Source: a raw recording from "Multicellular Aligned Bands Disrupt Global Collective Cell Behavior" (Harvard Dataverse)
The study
The authors confine primary pig aortic valve interstitial cells to microprinted circular collagen islands on soft (~20 kPa) polyacrylamide gels and study their collective organisation and behaviour.

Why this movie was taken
It is one of many untreated islands imaged about daily over culture days 1-4, to follow islands in standard medium (DMEM, 10% FBS). By the record's numbering, 6-1 is one of two islands cropped from one camera field. Cell type is inferred from the paper; the files are unlabelled. Single panel, 10x phase contrast, grey, no fluorescent marker; a caspase dye reportedly added before imaging is not shown. Island nominally 400 µm across; about 1 µm per pixel (inferred). Four frames, at 0.0, 27.5, 50.8 and 80.1 h; the first is about 24 h after seeding. Medium was reportedly changed every 48 h. Single cells cannot be followed between frames. The island was relocated and cropped each day, so position, focus and contrast vary; any black margin is outside the camera field. Each frame was divided by its smoothed background, then given one fixed contrast.

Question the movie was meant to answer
How, if at all, do the cover, shape and arrangement of cells on an untreated island change over these days?

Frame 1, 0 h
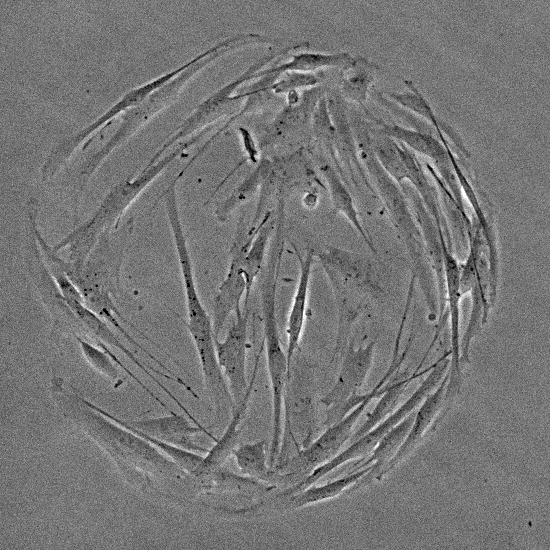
Valve interstitial cells are the fibroblast-like cells that maintain the aortic leaflet's matrix. They grip collagen through integrin adhesions and pull on it with actomyosin, and in other work stiffness, tension and TGF-β push them toward a contractile myofibroblast state. Here the collagen disc gives them a place to adhere, while the bare polyacrylamide around it offers almost none, so the cells must organise within a fixed circular border on a gel soft enough to deform. The experiment asks how cover, shape and arrangement change over days in serum medium, as division, migration, contraction and cell loss compete.

About a day after seeding, the cells have attached, spread and mostly elongated, but they have not formed a closed layer: sizeable cell-free gaps remain, especially in the left and central interior. Cells at the border lie along its curve in overlapping arcs, densest on the right and lower right, and stop at the collagen edge. Interior cells instead run across the disc, many roughly parallel, alongside broad, thin, faint cells. Border guidance is therefore already visible, probably because edge cells can extend only along or inward. A few small rounded bodies may be dying, dividing or poorly attached cells; phase contrast cannot show which, nor whether any cell is a myofibroblast.

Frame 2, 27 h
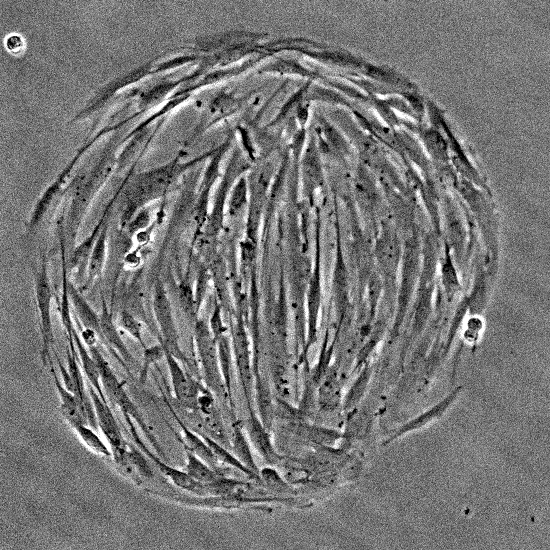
Over this day the cells have filled most of the interior gaps, turning a loose network into a crowded, nearly continuous sheet. Many more slender cell bodies now lie side by side, so division probably contributed, along with spreading and migration; the stronger contrast may exaggerate the crowding, and cells cannot be followed between frames.

Alignment has spread with cover. Interior cells form a broad parallel bundle across the disc, within about 5° of the axis of the sparse earlier cells, so the few that already spanned the disc may have set it. The bundle narrows toward two opposite ends, most clearly near the upper border, but both ends stay inside the rim, where border cells still curve with the edge and form an unbroken band over the top. Two orientations therefore coexist: crowded spindle-shaped cells generally align by contact, while the edge holds its own cells along the curve.

Filling is uneven: the lower-right border has lost its dense arcs, leaving a faint, smooth sector beside one spindle cell at the rim. Cells there may have detached, moved inward or flattened. Paired bright round bodies, in the left interior and at the right edge, could be dividing or dying cells.

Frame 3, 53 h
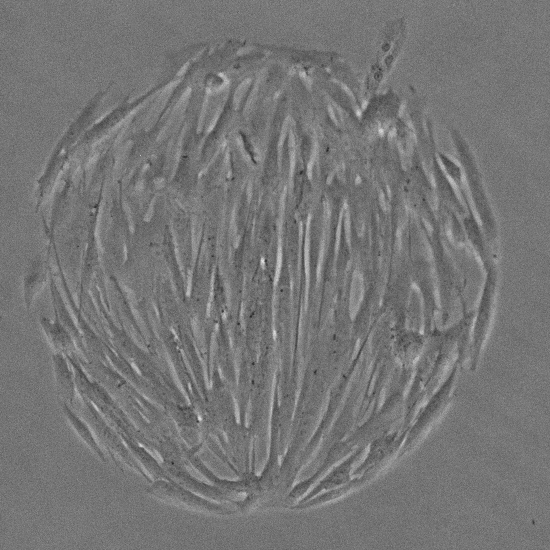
The bundle has pushed its ends out to the border. A day ago its foci lay inside the rim, under an unbroken upper band; now interior bundle and side arcs grade into one bipolar pattern, gathering sharply near the lower border and fanning more loosely onto the upper one. In other work, spindle-shaped cells that follow both their neighbours and a circular edge settle around two foci where those demands conflict [PMC8767198].

At the upper border the edge has lost much of its hold. The band of cells that ran along it is reduced to a faint strip, so cells there now meet the rim obliquely or end-on. Those border cells may have turned, migrated or detached; actomyosin tension along the bundle could favour this, but the movie does not report force. The outline has become irregular too, with a straight upper-left edge and an upper-right notch beside what looks like a vacuolated cell projecting past the collagen. A small step marks where a rim cell ends at the right edge.

Long cells again line the lower-right rim, so its earlier thinning was temporary; migration, respreading or division could have refilled it. The paired round bodies are gone, their fate unknown. Lower contrast makes density hard to compare, but cover remains nearly continuous.

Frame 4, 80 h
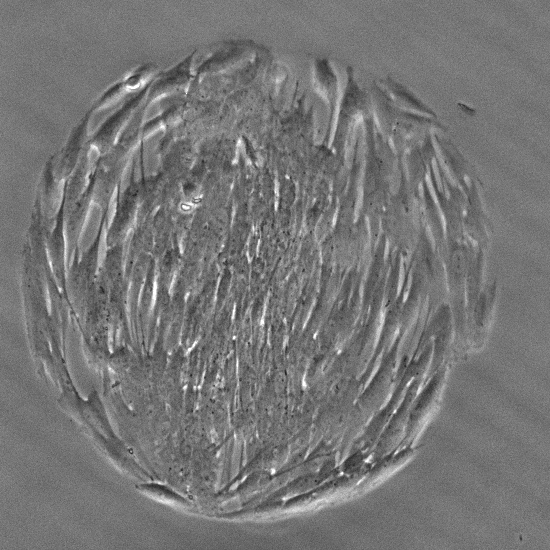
The cells keep the bipolar order within a sheet that looks denser, but its axis has turned by about 7° relative to fixed marks on the disc. The lower convergence persists, less sharply drawn, and has shifted some 30 µm along the border, with long cells sweeping along the lower-right rim beside it. The pattern is therefore stable in form while its cells still rearrange. Individual outlines in the interior merge into a finely granular layer broken by short bright slits that run roughly from pole to pole; division, overlap and deposited matrix could all contribute, though sharper contrast exaggerates the texture.

The upper border has not regained its band. Cells at the upper pole point end-on at the rim like fingers, with faint, smooth gaps between them, as expected if cells pulled back along their length, although focus is soft there and pulling is not measured. By contrast, border cells have rebuilt the upper-left rim as broad curved arcs, so that straight edge was reversible. The projecting vacuolated cell is gone, by retraction or detachment. The step at the right edge has widened, and a smooth strip inside the lower-left rim shows that cover remains uneven.

A bright body at the upper-left rim may be a dividing or dying cell; the smaller, irregular pair in the interior looks more like debris or cell fragments. Over these days the island fills, aligns and largely holds its pattern, with local loss at the rim but no wholesale loss.

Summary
Valve interstitial cells grip the collagen disc and align with both the edge and their neighbours, so a round border and a crowd of spindle cells together set the tissue's order. At 0 h, about a day after seeding, the cells were spread and mostly elongated but left large gaps. Some followed the rim while others crossed the interior. By 27 h they formed a nearly continuous sheet whose parallel bundle narrowed toward two ends inside the rim, under an unbroken band of border cells at the top; division, spreading and migration probably all helped. The lower-right rim thinned, then was repopulated by 53 h. At 53 h the bundle's ends had moved out toward the border, sharply focused below and fanned above, where the band of edge-parallel cells was largely lost and the outline became irregular. By 80 h the bipolar order persisted in a granular interior, its axis had turned by about 7°, and cells at the upper pole met the rim end-on with gaps between them, although the upper-left rim was curved again. Tension probably helps shape this order, but no force was measured; two marks fixed within the disc kept their spacing to within about 2%, so no gross shrinkage of the gel was detected.

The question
The movie answers partly. Cover rises clearly between 0 and 27 h and then stays nearly complete. Overall the island stays roughly circular, but its edge remodels locally: thinning at the lower right at 27 h, a flattened and notched upper border at 53 h, and at 80 h gaps at the upper pole and a wider step at the right edge, where a small one was already present at 53 h. Arrangement changes from sparse edge arcs plus interior cells to a bundle enclosed by edge arcs at 27 h, then to a bipolar sheet reaching the border at 53 h and retained at 80 h. Alignment along a common interior axis rises from about 0.7 to 0.95 on a scale where 1 is perfectly parallel, mostly by 53 h. Varying contrast and focus limit judgement of late density. Daily sampling and untracked cells leave mechanism unresolved.

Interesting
1. The axis may be inherited. Interior cells already ran roughly pole to pole at 0 h, and the axis stayed within about 5° through 53 h, while fixed marks rule out a camera rotation of more than about 2°. Early cells may template the sheet; I am moderately confident for this island. Three sibling islands start more circular or whorled and still become largely parallel, so sparse early cells cannot be the only route. Test by tracking nuclei hourly and comparing early with final axes across many islands.

2. The ends of the axis may be weak points. The upper border changed from edge-parallel to end-on cells and then opened into gaps, and sibling islands at 80 h show larger notches, mostly near the ends of their cell axis. Aligned fibroblast sheets contract most along their alignment once they detach [PMC13274700], so lengthwise pulling could peel cells from the poles. The lower focus also shifted along the border as the axis turned. I am moderately confident in the pattern and less so in the cause. Test with frequent imaging, orientation-field analysis, traction-force microscopy and myosin inhibition.

3. The interior becomes granular by 80 h while nearby rim cells stay distinct, and two sibling islands show the same at that time. This could mean layering or matrix accumulation, although focus could contribute; my confidence is low to moderate. Test with confocal nuclear and actin imaging, EdU labelling, and fibronectin and collagen staining.

